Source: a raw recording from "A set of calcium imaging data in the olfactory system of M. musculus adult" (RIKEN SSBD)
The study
The authors use in vivo two-photon GCaMP imaging at several stages of the adult mouse olfactory system (sensory neurons, their axon terminals in glomeruli, and mitral/tufted cells) to compare activity during nasal airflow and during odors at several dilutions.

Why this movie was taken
It is one recording of many, an increased-airflow trial; the same series includes odor trials such as amyl acetate. It shows olfactory bulb glomeruli, with the GCaMP signal inferred to be in mitral/tufted cell dendrites. GCaMP variant and airflow rates are not recorded. Artificial sniffing, one cycle per 0.6 s, is inferred. Stimulus onset is not recorded; about 43 s is inferred from signal timing in sampled trials of the series. Both panels show the same 489 x 24 µm strip. Top: gray fluorescence, lightly smoothed. Bottom: dF/F against the mean of 36-41 s, blurred by 4 µm: black no change, red +30%, yellow +80%, white +150% or more, blue -25%, cyan -50%. Frames are 0.110 s apart, each the mean of 3 scans, covering 36.0-63.8 s of a 70 s recording. No motion or bleaching correction, so movement or fading can mimic signal changes; detector offset was not subtracted.

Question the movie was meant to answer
Does fluorescence along the strip change when nasal airflow is increased, and if so where, when and in which direction?

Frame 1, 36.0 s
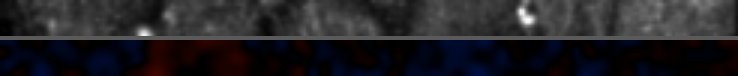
Mitral and tufted cells are near their resting activity here, while air probably already moves through the nose in sniff-like cycles of about 0.6 s. Each glomerulus is a ball of neuropil where sensory axons expressing one odorant receptor excite the dendritic tufts of these output cells, while periglomerular and short-axon cells supply inhibition. The GCaMP signal, inferred to lie in those tufts, reports calcium entering with spikes and synaptic input, and lags them by tenths of a second. The strip crosses several patches of textured neuropil, probably glomeruli, separated by darker gaps that may be borders or vessels. Two compact, very bright spots could be labelled somata or thick dendrites, and their brightness alone does not mean they are firing.

Raising the airflow asks whether the bulb responds without added odor. Many olfactory sensory neurons are known to be mechanosensitive, so stronger flow could excite some glomeruli, while lateral inhibition could quiet others.

For now, most of the strip lies close to its own 36–41 s average. One stretch about 70 µm long, roughly one glomerulus wide and beside the smaller bright spot, sits modestly above it. That could be spontaneous or sniff-locked activity, but a single frame cannot exclude noise or slight tissue movement.

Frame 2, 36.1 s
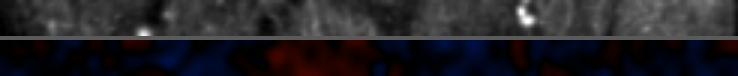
Mitral and tufted cells of neighbouring glomeruli are probably being driven at slightly different moments of the sniff cycle, at resting strength. The tufts beside the smaller bright spot slip from about 2% above their mean to about 3% below it, while the central patch, roughly 80 µm farther along, rises to about 4% above. The slight rise also covers the narrow dark border between the two patches, probably from out-of-focus tufts.

Bulb cells are known to follow the breathing rhythm without added odor, and tufted and mitral cells prefer different phases of it (PMC7378796), so glomeruli that are out of step would be no surprise. It need not mean that activity travels from one to the other. A fall of a few percent of the total signal is also within what GCaMP can lose in a tenth of a second, because only a small part of the calcium signal has to decay.

Changes elsewhere along the strip are nearly as large, so two frames cannot separate sniff drive from noise or slight tissue movement, and neither change counts as an airflow response.

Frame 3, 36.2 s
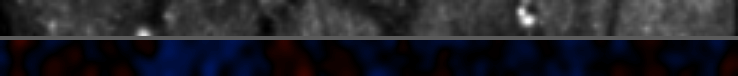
The output neurons still show no sustained response, and the tufts beside the smaller bright spot are probably losing calcium between two sniff-driven bursts. Their neuropil sinks further, to about 6% below its 36–41 s mean, while the central patch slips from about 4% above its mean back to it. The central patch thus turns down about a frame after its neighbour, as expected if both follow the same sniff with different delays.

Periglomerular or short-axon cell inhibition could lower tuft calcium, but it is not needed: a mean that includes the peaks of sniff-linked fluctuations must lie above their troughs. A downward step in two frames running, confined to one glomerulus, is also harder to get from random flicker. A real sniff rhythm should return in the same glomerulus about every 0.6 s, and 0.2 s is too short to test that.

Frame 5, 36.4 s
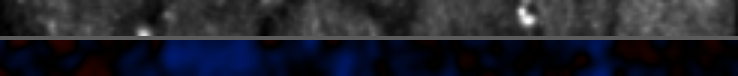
The tufts of one glomerulus are probably emptying of calcium together, as in the lull between two sniff-driven bursts. The neuropil between the smaller bright spot and the narrow dark border before the central patch, about 65 µm long, reaches 9–10% below its 36–41 s mean at 36.3 s and stays there at 36.4 s. The decrease fills this patch and fades near its dark borders, as expected if mitral and tufted tufts sharing one receptor input vary as a unit.

The central patch also dips, to about 5% below its mean, after its high at 36.1 s, and the neuropil around the larger bright spot dips briefly by a similar amount. A trough shared by several glomeruli, but deepest in one, fits a common sniff input that each glomerulus weights differently. It needs no active inhibition. The bright spots hold their positions, which argues against sideways drift, though not against a focus shift. Whether these glomeruli follow the sniff cycle depends on their calcium rising again at regular intervals.

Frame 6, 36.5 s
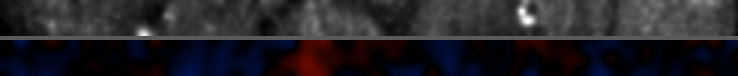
The tufts of the central glomerulus are probably gaining calcium from the next sniff. Their neuropil climbs from about 4% below its mean to about 4% above within one frame, and passes 10% in its brightest stretch next to the narrow dark border. GCaMP can brighten that quickly when synaptic input and spikes let calcium in. The same patch was high at 36.1 s and low at 36.3–36.4 s, so this upturn after about 0.4 s is where the rising side of a 0.6 s cycle should fall. Its peak may still lie ahead.

The neighbouring patch beside the smaller bright spot recovers from about 9% to 4% below its mean. A low lasting two frames and followed by a climb is what the trough of such a cycle should look like, so it supports my reading of tufts emptying and refilling as a unit. Only part of the central patch takes part strongly, and a small focus shift could contribute. Nothing here is an airflow response: the changes stay small and around the mean.

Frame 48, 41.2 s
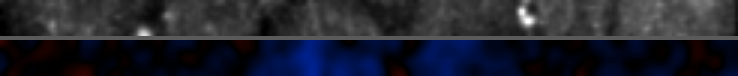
The tufts of at least two glomeruli fill with calcium and empty again at every sniff, so the resting bulb is already being driven by moving air. Over about eight cycles since 36.5 s, the patch beside the smaller bright spot has risen and fallen by about 5% either side of its mean with a period of 0.60 s. The central patch does the same by 4–5%, trailing by roughly 0.07 s, and the neuropil around the larger bright spot follows more weakly. In the latest cycle the first patch goes from 8% below its mean at 40.5 s to 10% above at 40.8 s and is back near it at 41.2 s, while the central patch sits about 10% below.

The rhythm fills these patches and respects their dark borders, and the tissue shifts sideways by less than about 0.3 µm, so drift does not explain it. Mechanosensitive sensory neurons are a likely source, because sniff-locked input without added odor is well known (PMC7378796). Odor traces in the air are an alternative.

The neuropil beyond the wider dark gap also dips, by about 7%, but shows no clear rhythm of its own. No sustained airflow response is visible, as expected before the inferred onset near 43 s.

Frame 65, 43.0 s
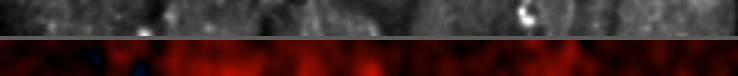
Mitral and tufted cells of several glomeruli take up calcium almost together here, which could be the first sign of the stronger airflow. At 42.9 s the neuropil from the smaller bright spot through the central patch was 3–4% below its mean; one frame later both patches are about 11–12% above it, the neuropil around the larger bright spot is about 9% above, and a narrow strip on the other side of the smaller spot about 8%. Mechanosensitive sensory neurons could drive many glomeruli at once, and GCaMP can brighten this fast.

The rise comes where the resting rhythm predicts. The patch beside the smaller spot troughed at 42.4 and 42.9 s, so its next upstroke was due now. The step is nevertheless about twice the usual one for a single frame, as if an ordinary sniff had arrived with more force.

The tissue across the wider gap and the far end rise by only about 5%, and the far end had already reached 8–10% at 42.3–42.5 s, alone and before this event. A focus shift remains possible, because the rise is so abrupt and faintly includes the gaps. One frame cannot establish a sustained response.

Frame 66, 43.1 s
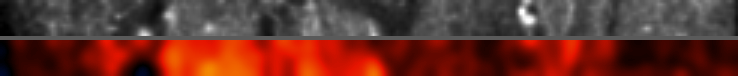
Mitral and tufted tufts in at least two neighbouring glomeruli are now loading calcium strongly, probably because a shared excitatory drive has reached them. The rise that began at 43.0 s roughly triples within 0.1 s: the patch beside the smaller bright spot reaches about 40% above its mean and the central patch about 30%, well beyond the 5–10% swings of the resting sniff rhythm.

The patches start together but climb unequally, with the central one behind, as it was at rest. Neuropil around the larger bright spot gains about 20%, as does a strip about 20 µm wide on the other side of the smaller spot; the far end gains only about 7%. Stronger airflow acting on mechanosensitive sensory neurons could produce this, if glomeruli differ in mechanical sensitivity.

The smaller bright spot stays near baseline beside the strongest response, and the rise drops to about 12% in the dark gap beyond the central patch. The tissue shifts sideways by only about 0.3 µm, too little to brighten whole patches. Together with the continued climb, this makes a focus shift less likely. The narrow border between the two patches also brightens, probably from out-of-focus tufts. No clear suppression accompanies the rise, and its duration is unknown.

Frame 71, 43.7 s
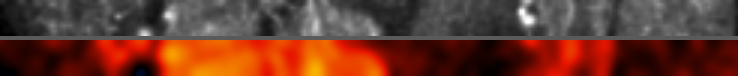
The mitral and tufted tufts are probably being driven by sniff-paced bursts far stronger than those at rest, with calcium only partly cleared between them. The patch beside the smaller bright spot peaks near 57% above its mean at 43.3–43.4 s. The central patch reaches a similar level only at 43.4 s, passing 80% in its brightest stripe. Both then sag to about 40%, the first at 43.6 s, the central one at 43.7 s, when the first patch is already climbing again. That upturn comes about 0.65 s after the 43.0 s onset, close to one 0.6 s cycle.

Stronger flow thus seems to enlarge each sniff's burst and raise the level between bursts, and it leaves the rhythm and the order of the two glomeruli unchanged. The central patch already trailed at rest, so the lag is better explained by a later phase of its input or output cells than by summation.

Neuropil around the larger bright spot and the strip on the other side of the smaller one follow the same course at about half the size, peaking near 30% and easing to 20–25%. Tissue across the wider gap falls back toward baseline from about 13%. Such selectivity fits glomeruli differing in mechanical sensitivity or inhibition. No clear suppression appears.

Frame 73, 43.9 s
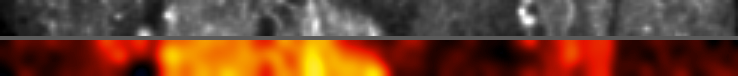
Mitral and tufted tufts are taking up calcium from a second strong sniff-paced burst, confirming the upturn at 43.7 s. The patch beside the smaller bright spot reaches about 59% above its mean at 43.8 s and then levels off. The central patch is still climbing at 43.9 s, to about 57% on average and above 90% in its brightest stripe.

The central patch trails by about a frame again, as it did at rest and in the first burst, which favours a fixed difference in the timing of its input or output cells. The second burst reaches the same level as the first, so neither strong adaptation nor large build-up is evident yet.

Neuropil beyond the larger bright spot also returns nearly to its first peak, about 27%, and still ends at its dark border; the strip on the other side of the smaller spot does the same. The tissue across the central gap and the far end stay within 10% of their means. Repetition confined to the same glomeruli fits stronger flow enlarging each sniff's drive, although the airflow itself is not recorded.

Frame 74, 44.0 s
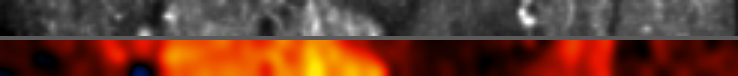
The mitral and tufted tufts beside the smaller bright spot are beginning to clear calcium as the second burst's drive fades. Their neuropil slips from about 57% to 46% above its mean, about 0.3 s after the upturn at 43.7 s, much as the first burst peaked and then sagged. The central patch stops climbing and eases less, from about 57% to 52%, with its brightest stripe still above 80%, so it again follows a little later. The modest loss fits GCaMP's gradual fall, with calcium carried over into the next cycle.

The glomerular tissue beyond the larger bright spot also weakens a little, to about 24%, but keeps its sharp far border, and the strip on the other side of the smaller spot eases likewise. The brief rise right beside the larger spot largely disappears; such a fast local loss is better read as flicker or slight movement. A small area at the smaller bright spot, which the strip edge cuts, dips perhaps 10% below its mean; one frame that shallow does not show inhibition, and a shift of a fraction of a micrometre could produce it. A trough near 44.2 s would continue the sniff pacing.

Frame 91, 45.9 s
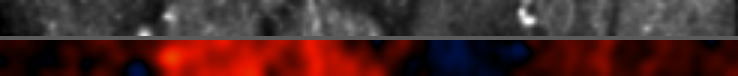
The mitral and tufted tufts are still driven at each sniff cycle, but the drive now appears to be adapting. In the patch beside the smaller bright spot, successive peaks fall from 59% at 43.8 s to 49, 43 and 45% at 44.5, 45.0 and 45.7 s. Calcium is low at 45.3–45.5 s (about 23% above its mean) and back to 26% by 45.9 s. That spacing is close to 0.6 s throughout.

The central patch loses more, its peak falling from 57% to about 29%; it still trails slightly, staying at 28% at 45.8 s when its neighbour has already dropped from 45 to 36%. The glomerulus past the larger bright spot keeps a pulse of only about 14%, and the strip on the other side of the smaller spot has faded to 10% or less. Such unequal loss fits sensory adaptation, presynaptic inhibition or growing lateral inhibition better than uniform bleaching.

The neuropil across the central gap dips by only about 3% on average at 45.3 and 45.9 s. It varied that much before the response, so these dips are no evidence of lateral inhibition. The dip at the smaller bright spot comes and goes and is better read as slight displacement.

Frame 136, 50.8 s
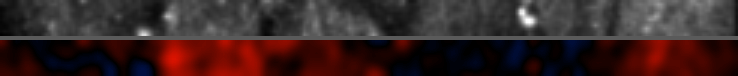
The mitral and tufted tufts of the glomerulus beside the smaller bright spot still respond at every sniff nearly 8 s after the first rise, but their drive keeps weakening slowly and unevenly. Burst peaks run from 46% above their mean at 46.9 s through 40% at 48.1 s to 26–28% at 49.3–49.8 s, then recover to 37% at 50.5 s. Between bursts calcium falls to about 12% at 49–50 s and 18% at 50.8 s. The central glomerulus has faded further, peaking at 10% near 49.4 s and about 21% at 50.5 s, and still trails by less than 0.1 s. Adaptation or inhibition therefore probably differs between glomeruli.

At the far end, neuropil past the dark border pulses in opposition: it is about 8–10% above its mean when the two patches are low (50.3 and 50.7–50.8 s) and about 2% above it when they are high. The reversal is sharp at the border and fills the tissue beyond, which fits tufts driven in another phase of the sniff, or inhibited while the others fire. Tufted and mitral cells are known to prefer different phases (PMC7378796). Sideways movement explains it poorly, though a breathing-linked focus shift is not excluded. The tissue across the central gap stays near its mean.

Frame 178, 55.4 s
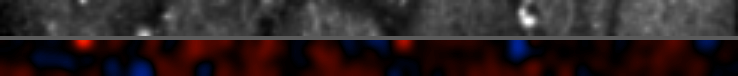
The mitral and tufted tufts have lost most of their response by a gradual decline, cycle by cycle. Burst peaks in the glomerulus beside the smaller bright spot fall from 37% above their mean at 51.1 s to 33% at 52.3, 23% at 53.5, 18% at 54.7 and 15% at 55.2 s. Calcium between bursts drops to about 5–7%, and by 55.4 s it is at 6% again. The central glomerulus varies more, with peaks of 24% at 51.7 s, 21% at 53.6 s, 17% at 54.8 s and 11% at 55.2 s.

Sensory adaptation or presynaptic inhibition could produce such a slow loss while the flow continues; the timing of the flow is not recorded. Bleaching alone is unlikely, because neighbouring neuropil stays near its mean. The remaining pulses keep the sniff period, and the central patch still trails slightly, so weak drive persists.

The tissue across the central gap brightens by about 9% around 51.4–51.7 s, outlasting one sniff cycle, perhaps as spontaneous activity of its own. A bright point at the strip edge at 55.4 s and the small dips at both bright spots, which do not spread into whole glomeruli, are better read as displacement of a few tenths of a micrometre.

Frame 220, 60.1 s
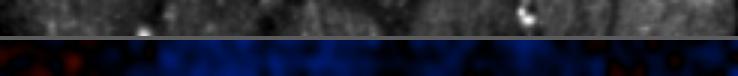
The mitral and tufted tufts that were driven earlier now hold less calcium than before the response, as if their input has fallen below its resting strength. The glomerulus beside the smaller bright spot drops through its mean at 55.6 s, averages about 7% below it by 57 s and about 12% below by 58–59 s. In the latest cycle it swings between 7% and 14% below, deepest at 59.7–59.8 s. The central glomerulus follows, moving between about 3% and 12% below. Both still pulse every 0.6 s, but by about 3% either side of their level, compared with about 5% at rest.

Weaker pulses as well as a lower level suggest reduced sniff drive, not simply lost fluorescence. With stronger flow probably over, adapted sensory neurons, presynaptic inhibition or after-hyperpolarization could cause it.

The neuropil between the larger bright spot and its dark border has also sunk, by 5–8%, whereas tissue beyond the smaller spot stays at its mean. Tissue across the central gap even rises about 8% at 58.2–58.6 s, so uniform bleaching or dimmer light fits poorly. Uneven bleaching or slow focus drift remains possible, since the narrow border between the two patches dims too. A return toward the mean would favour reversible suppression.

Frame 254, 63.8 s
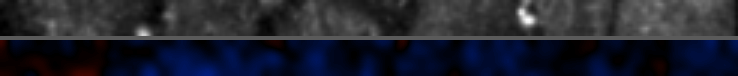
The mitral and tufted tufts keep following the sniff cycle, with pulses back near their resting size but from a level still below the mean, and with no sign of the earlier strong drive. The glomerulus beside the smaller bright spot is about 12% below its mean at 63.4 s, within 2% of it at 63.6–63.7 s and lower again at 63.8 s. The central glomerulus, about 14% below at its lowest, recovers only at 63.7 s, again trailing by about a frame. Over the last two seconds these swings reach about 5 and 4% either side, up from about 3% near 60 s, while the average level has risen only from about 10% to 7–8% below.

Regrowing pulses argue that the sniff input was weakened reversibly, and fixed bleaching cannot explain them. The lower level itself is less certain. Tissue across the central gap, which was briefly 5% above its mean near 61.4 s, and parts of the far end now also lie 3–6% below, though tissue beyond the smaller bright spot does not. Slow focus drift or uneven bleaching may therefore contribute.

The clear event remains the rise from 43.0 s, strongest in two glomeruli, pulsing and then declining. That fits airflow-driven input, although the flow itself is unrecorded; true suppression remains unproven.

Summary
Sensory axons sharing one odorant receptor excite the mitral and tufted cell tufts of a glomerulus, while local interneurons limit that drive. The GCaMP signal, inferred to be in the tufts, reports the resulting calcium with a lag. From 36 to 43 s two neighbouring glomeruli already pulsed every 0.60 s, by about 5% either side of their means, the central one about 0.07 s later. From 43.0 s, in step with that rhythm, both loaded calcium strongly, averaging 57–59% above their means at the peaks of the first two bursts. Neuropil around the larger bright spot and a narrow strip on the other side of the smaller one reached about 30%; tissue across the central gap hardly responded. The bursts kept the sniff period and the order of the two glomeruli while they declined, the central one faster. That suggests adaptation or presynaptic inhibition. The remaining response ended at about 55.5 s, probably with the stronger flow. Calcium then settled about 10% below its mean, with weaker pulses that regrew by about 62–63 s while the level recovered only slightly.

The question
Yes, fluorescence changes, but airflow was not recorded and no trial without a stimulus was compared. The main direction is up, from 43.0 s to about 55.5 s, in the two glomeruli between the smaller bright spot and the central gap, and more weakly and briefly around the larger bright spot. Frames at 43.1–43.9 s show this best. The tissue shifted sideways by less than about 0.5 µm, and the pattern follows glomerular borders. An amyl acetate trial of the same strip gives a different map: the glomerulus beside the smaller bright spot responds again, the central one does not, and the tissue across the gap and beyond the larger spot responds strongly. A fixed artefact of the stimulus period would not do that. Both responses end near 55–56 s, which suggests a common stimulus end. The later decrease, seen at 60.1 and 63.8 s, is less certain, since focus drift and bleaching were not corrected.

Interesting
1. Stronger flow appears to enlarge a resting sniff rhythm without changing its period or the lag of the central glomerulus. Mechanosensitive sensory neurons are the likely source; other work reports glomerulus-specific oscillations that grow with airflow at constant phase (reviewed in PMC12506969). Confidence is high for the rhythm and lag, moderate for the mechanical cause. Imaging axon terminals at several flow rates with cleaned air would test it.

2. The most strongly driven glomerulus undershoots, and its sniff pulses shrink by about 40% before regrowing. In the odor trial it responded about as strongly yet showed little undershoot or pulse loss, so neither response size nor simple bleaching explains it. Adapted mechanical input could. Confidence is moderate, from one trial of each kind; a calcium-insensitive reference label and repeats are needed.

3. The far end pulses nearly half a cycle out of step, with a sharp reversal at its dark border. Its cells may fire in another sniff phase or be inhibited while the others fire. Confidence is moderate, because a breathing-linked focus shift is not excluded. Imaging several depths, and blocking GABA receptors locally, would separate these.

